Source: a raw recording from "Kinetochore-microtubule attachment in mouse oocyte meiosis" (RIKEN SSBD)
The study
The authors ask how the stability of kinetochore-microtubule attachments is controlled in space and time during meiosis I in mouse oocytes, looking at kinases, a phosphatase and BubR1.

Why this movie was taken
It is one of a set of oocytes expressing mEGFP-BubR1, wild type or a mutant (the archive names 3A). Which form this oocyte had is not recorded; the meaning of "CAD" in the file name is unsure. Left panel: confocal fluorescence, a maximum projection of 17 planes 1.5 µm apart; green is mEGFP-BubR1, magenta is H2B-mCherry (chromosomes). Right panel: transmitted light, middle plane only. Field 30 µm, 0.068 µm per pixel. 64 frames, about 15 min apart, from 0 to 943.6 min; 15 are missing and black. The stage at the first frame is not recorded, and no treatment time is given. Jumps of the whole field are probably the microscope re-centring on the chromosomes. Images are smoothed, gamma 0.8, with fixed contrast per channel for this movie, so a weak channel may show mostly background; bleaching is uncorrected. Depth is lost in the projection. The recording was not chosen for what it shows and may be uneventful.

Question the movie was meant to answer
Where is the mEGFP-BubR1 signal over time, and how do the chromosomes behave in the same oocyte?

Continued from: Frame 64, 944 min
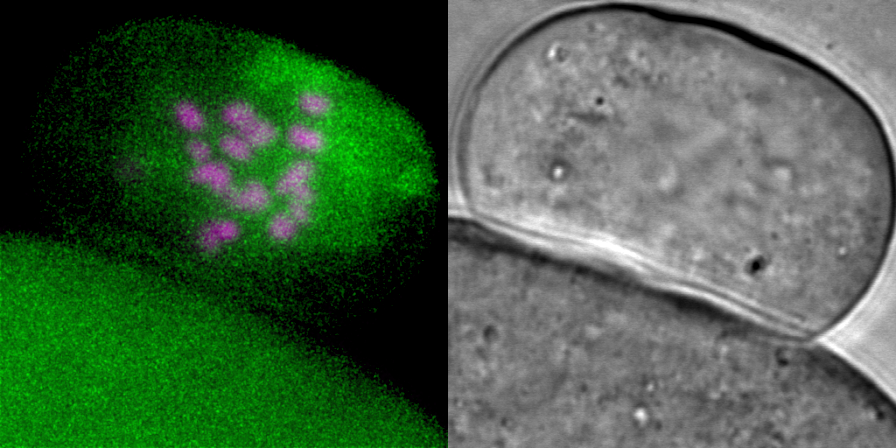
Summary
A mouse oocyte must first separate homologous chromosomes, keep one set, and then hold its sister chromatids together. Kinetochores reach this by exchanging unstable microtubule contacts for stable ones, while BubR1 serves the checkpoint and, in other work, recruits PP2A-B56 to stabilise attachments.

This oocyte began in prophase arrest. Its nuclear envelope broke down between 15 and 45 min. Bivalents condensed, formed a prometaphase ring by 105 min, and by 240-285 min lay in a loose belt across an apparently bipolar spindle. Homologs separated between 359 and 374 min. The retained chromosomes clustered by 419 min, then reopened as prometaphase II by 494 min without a visible nucleus. They gathered by 614 min and held a metaphase II-like plate from about 689 to 809 min, tilting as the oocyte or spindle turned. From 824 min the view held the first polar body, whose chromosomes stayed condensed but disordered. The oocyte's final state was not recorded.

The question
Partly answered. mEGFP-BubR1 was near noise and apparently excluded from the nucleus at 0 min. It marked about 20-40 kinetochore-like foci from 45 to 210 min, with no lasting loss of brightness once the ring had formed. The foci then fell to about eight at 285 min and a few or none at 330-359 min, while the diffuse pool beside them changed little, so bleaching alone is unlikely. None was distinct in anaphase (374 min). At 419 min the diffuse signal was strongest over part of the clustered chromatin. A few foci returned in prometaphase II (494-614 min), and none was distinct at 734-809 min. Foci were thus clearest while chromosomes were unaligned, consistent with loss as attachments matured. Alignment alone need not remove them: in sister recordings with unknown constructs, many foci stayed on bivalents already gathered at the equator, and human oocytes keep BUBR1 at metaphase I and II kinetochores [PMC5347135]. A diffuse pool filled the spindle-like zone throughout much of both divisions, and the oocyte cytoplasm also kept brightening, roughly doubling from 494 to 749 min, probably through continued synthesis. Without tubulin or a kinetochore marker, neither attachment stability nor spindle binding is shown. Projection, the rising diffuse pool and the unknown construct prevent any conclusion about mutant function.

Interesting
1. Anaphase I came about 5-6 h after envelope breakdown, from an uneven belt (359-374 min). Three sister oocytes took about 5.5-6, 7.5-8 and 8-8.5 h. The checkpoint is known to tolerate rare misaligned bivalents [PMC3898714], or expressed BubR1 may alter timing. The timing is fairly certain, the cause is not. Compare uninjected, wild-type and mutant oocytes, with cold-stable microtubule and segregation assays.

2. Diffuse BubR1 formed two lobes that turned with the metaphase II plate (689-809 min). This could be spindle association or soluble protein where organelles are excluded. Co-movement is clear, binding is not. Image tubulin with mEGFP alone, use FRAP, and depolymerise microtubules.

3. The first polar body, nearly 30 µm across its long dimension, kept condensed chromosomes for two hours, beside a BubR1 zone that was displaced from 899 min (824-944 min). It may retain Cdk1 activity but lack an ordered spindle. Persistent condensation is clear, the mechanism is a guess. Use a Cdk1 sensor, tubulin and pericentrin, and measure polar body volume to test whether its size reflects spindle position at anaphase.

